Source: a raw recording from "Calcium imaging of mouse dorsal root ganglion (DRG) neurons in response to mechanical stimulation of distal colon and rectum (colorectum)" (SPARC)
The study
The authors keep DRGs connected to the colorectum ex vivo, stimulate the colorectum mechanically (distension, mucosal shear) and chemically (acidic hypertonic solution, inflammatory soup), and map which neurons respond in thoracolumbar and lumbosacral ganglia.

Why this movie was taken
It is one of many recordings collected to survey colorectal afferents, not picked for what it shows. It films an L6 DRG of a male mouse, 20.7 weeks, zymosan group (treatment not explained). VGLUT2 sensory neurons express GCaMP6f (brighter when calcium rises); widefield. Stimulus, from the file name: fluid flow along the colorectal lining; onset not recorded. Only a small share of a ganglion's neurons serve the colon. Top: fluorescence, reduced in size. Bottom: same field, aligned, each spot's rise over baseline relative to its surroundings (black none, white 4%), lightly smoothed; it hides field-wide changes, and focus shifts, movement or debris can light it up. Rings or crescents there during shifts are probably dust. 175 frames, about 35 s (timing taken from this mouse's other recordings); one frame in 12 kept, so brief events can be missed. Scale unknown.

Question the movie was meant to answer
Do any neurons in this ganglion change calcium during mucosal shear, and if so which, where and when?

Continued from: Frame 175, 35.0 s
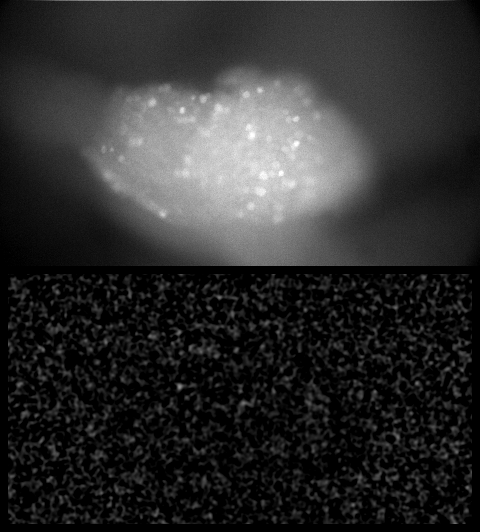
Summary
This L6 ganglion holds sensory-neuron somata whose peripheral axons carry spikes from their targets; a few supply the attached colorectum. Spikes reaching a soma open calcium channels, and GCaMP6f brightens until pumps and organelles clear the calcium.

Most VGLUT2-lineage somata stayed quiet. The ganglion jerked at 4.8 s, stayed slightly displaced and moved back at about 27 s, probably as flow started and stopped. The upper-right cell rose first (5.0–5.2 s), peaked near 6.4 s, sagged, paused at about 16.7–17.5 s, then signalled unevenly until about 27.5 s. The right-flank cell rose four times, at about 5.6–7.4, 8.9–11.5, 21–23.5 and 24–28 s. A central cell responded once, at about 5.2–7.5 s. All three were silent afterwards.

Less certain are brief marks at the left tip (12 and 19.6 s) and in the lower right cluster (12.1, 19.6 and 26.6 s), one upper-left patch (29.4 s), and slow late rises in the left-central ganglion and near the upper-right cell.

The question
Probably yes. Three neurons change calcium while shear was probably on: upper-right, right-flank and central. Each brightens by about 2%, and the changes survive allowance for movement and focus. In a second shear recording of this ganglion at another focus, signals at the same three places are rounder and stronger, and start in the same order within about 1.5 s of a similar jerk. That favours out-of-focus somata over dust.

The link to shear is inferred from tissue movement, because flow was not recorded. It is strongest for the upper-right cell, which is active only between the two shifts here. In two recordings that probably show distension, the same cell responds four times, as it would to four pressure steps, so it probably serves the colorectum. Responding to both stimuli, at all four pressures, defines a muscular-mucosal afferent in earlier work (PMC6513768).

The other two are less tied to the stimulus. In those recordings the right-flank cell fires on some steps and after others, and the central cell fires once before the first tissue shift, so some of their firing may be spontaneous. Two compact spots on the lower margin, lit from the first shift to the second, show what displacement alone can produce.

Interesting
1. The upper-right cell sags but persists through about 22 s of probable flow, while the central cell fires once and stops. They may be slowly and rapidly adapting afferents. Confidence is moderate for the first and low for the second. Repeated shear with logged flow would test this.

2. The right-flank cell's transients came in two pairs, starts about 3 s apart within each pair and about 12 s between pairs. Gut contractions, pulsed flow or intrinsic bursting could set this. Confidence is low, since the second shear recording shows different spacing. Recording colonic pressure, then blocking contractions, would separate these.

3. The responders were blurred at this focus and clearer at another, so the quiet of the sharp somata here partly reflects which depth was filmed. Earlier work imaged several planes 50 µm apart for this reason (PMC6513768). Retrograde labelling from the colon with volumetric imaging would show how many afferents one plane misses.

